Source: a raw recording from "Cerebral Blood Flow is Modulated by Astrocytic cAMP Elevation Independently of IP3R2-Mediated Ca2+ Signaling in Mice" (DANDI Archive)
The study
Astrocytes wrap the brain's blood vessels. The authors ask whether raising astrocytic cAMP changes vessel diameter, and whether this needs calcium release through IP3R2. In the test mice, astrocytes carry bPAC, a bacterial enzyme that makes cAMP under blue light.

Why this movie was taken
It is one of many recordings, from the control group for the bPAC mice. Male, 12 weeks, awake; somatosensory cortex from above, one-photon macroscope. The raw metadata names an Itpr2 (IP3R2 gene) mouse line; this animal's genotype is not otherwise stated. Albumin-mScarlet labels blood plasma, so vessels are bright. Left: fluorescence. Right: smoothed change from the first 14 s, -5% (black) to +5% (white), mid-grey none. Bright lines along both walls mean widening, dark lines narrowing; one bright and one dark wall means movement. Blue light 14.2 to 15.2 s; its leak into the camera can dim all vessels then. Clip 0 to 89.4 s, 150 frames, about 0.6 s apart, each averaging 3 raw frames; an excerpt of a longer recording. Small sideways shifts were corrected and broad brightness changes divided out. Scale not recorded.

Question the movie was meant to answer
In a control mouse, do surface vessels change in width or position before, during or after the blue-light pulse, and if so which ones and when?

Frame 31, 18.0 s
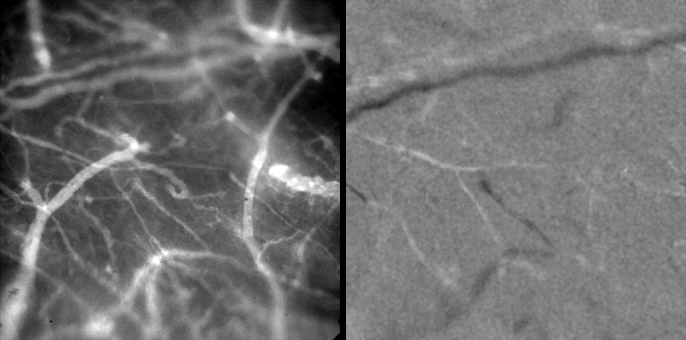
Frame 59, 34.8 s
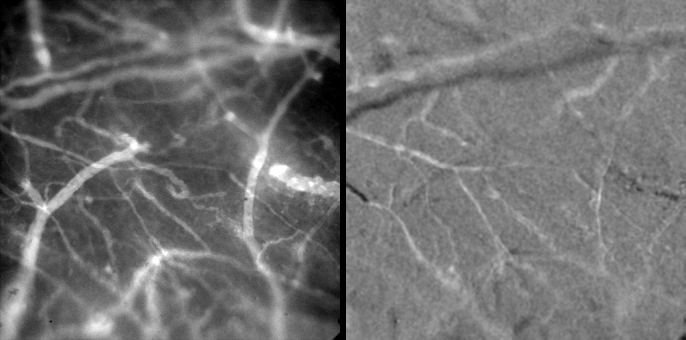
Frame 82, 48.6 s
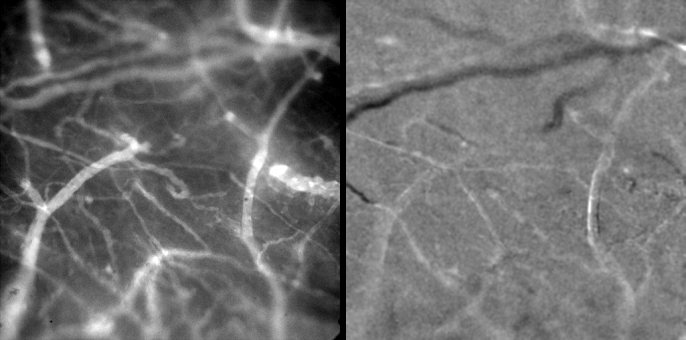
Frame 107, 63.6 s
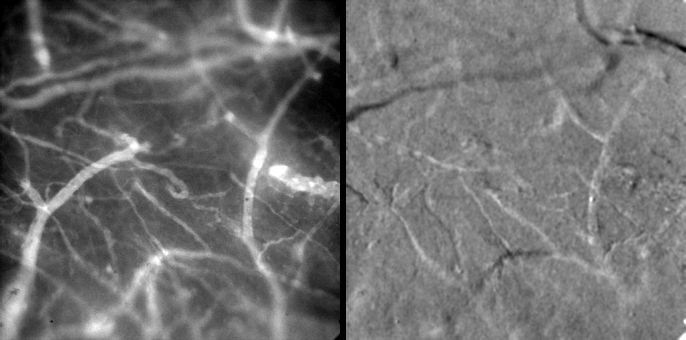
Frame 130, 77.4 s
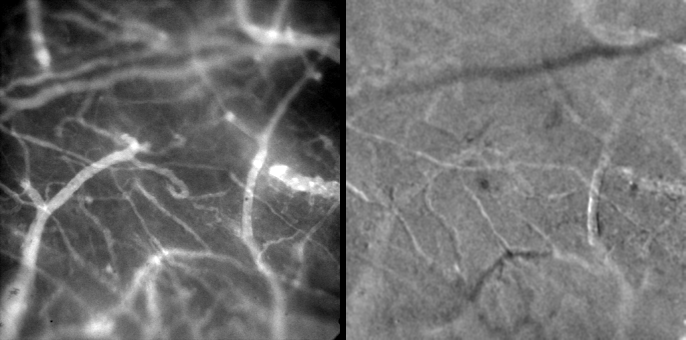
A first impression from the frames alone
A junction with several discrete filling states, possibly a switch between feeding vessels. Seen: one state has a bright loop with a dark continuation (12.6, 20.4, 53.4, 78.6, 81.6 s). Another has a dark short segment with a bright thin vessel beyond it (4.8 s and most sampled frames from 25 to 35 s, strongest down the vessel at 30.6 s). A third has a bright short segment (0.6, 7.2, 58.2, 84.0 s). The changes are abrupt, within a frame or two. Established: red cells partition unequally at branch points, and flow through a connecting capillary can stop or reverse when end pressures are similar. Inference: the thin vessel may receive blood from different limbs in turn, so a local reversal is possible. The notes recorded the flashes and dark episode but not the set of states.

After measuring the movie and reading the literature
Vessel branch brightens in time with wider rhythm
In one awake control mouse, a small brain-surface vessel branch brightened 19 times in 90 seconds, each time at the same phase of a four-second rhythm in a nearby vessel, probably because it briefly carried fewer red cells; flow direction was not measured.

Flow direction, breathing and depth were not recorded, so the cause of what follows is inferred.

Blood plasma glows here and red cells do not. At the left edge two limbs and a stem meet, and a thin vessel lies beyond a crossing large vessel. The reader described several filling states.

The pictures are real. All five bright-loop frames have a bright lower limb with dark stem and thin vessel; from 25 to 35 s the upper limb is dark and the thin vessel bright in 17 of 17 frames. Motion and clipping do not explain them.

A closed set of states is not there. The lower limb acts like a switch, the stem and thin vessel are skewed, and the upper limb is nearly continuous; 15 of 16 combinations occur. The lower limb flashes 19 times. The thin vessel dips in 15, the stem goes clearly dark in 12, and both do so in only 11.

What the reader missed is the timing. All 19 flashes fall within one frame of a trough in a neighbouring thin vessel, where chance would give 46%; four of 23 troughs have no flash. The common rhythm is about 0.24 Hz, although two large vessels have their strongest peaks elsewhere. Breathing aliasing is reduced by frame averaging but not excluded.

The lower limb more than doubles in contrast with little change in fitted width, which favours fewer red cells over widening; the dim-state fit is unstable. The upper limb can hold bright and dark lanes side by side, as expected if plasma and red cells divide at a branch or two streams meet. Against a simple junction, the limbs do not balance and the signal breaks at the crossing. A hidden limb or overlapping dural vessels is possible; a similar preparation leaves dural vessels visible.

Reversal was tested as far as the movie allows. Of 25 dark fronts in the thin vessel, 3 reach the near part first, 6 the far part first, and 16 are too fast to order. That neither shows nor excludes reversal, and I lowered its probability.

No other movie shows this junction pattern. A detector that finds 50 of 50 inserted copies of the pulse finds no matching sites in four of five movies and four looser ones in one bPAC mouse. The rhythm-locked pattern is therefore one junction in one recording.

Alternating red-cell distribution at bifurcations is published, as are oscillating network models. What remains new is a visible, rhythm-locked surface example. The source paper could not be read.

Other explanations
1. Alternating feed with local reversal, about 12% (lowered after testing). For: at 7.2-7.8 s the thin vessel's middle and far part is dark before the near part. Test: of 25 matched dark onsets and clearings, 3 are near-first, 6 far-first and 16 unresolved within 0.3 s. Both signs occur, but most are too fast for 0.6 s frames, and a side branch could fill the far part. Average lag slightly favours stem to far end.

2. Width changes, under 5%. Sigma 1.45 versus 1.40 px. Against this verdict: the dim-state fit is unstable and the vessel is near the resolution limit.

3. Motion, focus or lamp artefact, under 3%. Neighbours change with opposite signs; the weak sharpness correlation remains.

4. The rhythm is aliased breathing or heartbeat, about 10%, separate from the contrast mechanism. Averaging three frames attenuates a breathing alias about eightfold (my calculation), which does not exclude it. The brightness changes themselves cannot come from averaging; averaging can merge states and hide fronts.

5. Response to blue light, under 3%: 2 pulses in 14.2 s before it, 17 in 75 s after (binomial p 0.76).

6. Overlapping dural and pial vessels instead of one junction: possible, not testable here. A paper with a similar preparation thins the skull until dural vessels are visible. It weakens the stem-to-thin connection but not the pulses.

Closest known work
Nearest opened: PMC6750893 (passages): simulation and in vivo cortical capillary velocities, with alternating distribution of red cells at divergent bifurcations and anticorrelated outflow velocities. Same: alternation at a branch. Differs: capillary scale, mainly time-averaged, no plasma-label movie, no several-second rhythm. Left as new: one surface-vessel example with 19 of 19 pulses phase-locked to a neighbouring vessel.

PMC9270315 (opened, passages): theory that a redundant vessel plus haematocrit splitting can oscillate by itself; cites in vivo and in vitro oscillations. Differs: model; here many vessels share the rhythm.

PMC9606131 (opened, passages): albumin-mScarlet plasma label; dark stripes are red cells; supports the contrast reading.

PMC10487464 (opened, passages): same label, awake, thinned skull, macroscope; arteriole diameters, no filling states in passages read.

PMC3488699 (opened, passages): reference list includes 0.1 Hz cerebral vasomotion, slower than this rhythm.

Not opened: PMC11480766, PMC5114676, PMC7571285 (red-cell partition in microchannels).

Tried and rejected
Three closed states: rejected (15 of 16 combinations). Full switch on every pulse: rejected (11 of 19). Light-evoked: rejected (p 0.76). Motion, duplicates, clipping: rejected. Width as main cause: disfavoured. Simple balance among limbs: fails (R2 0.26 and 0.18). Reversal from front order: inconclusive (3 near-first, 6 far-first, 16 unresolved). Lags in the thin vessel peak at zero frames. One run stopped on an index error after its main results; the rest was redone in a check. Fisher odds ratios ignore autocorrelation and are replaced by the shift tests of a check.

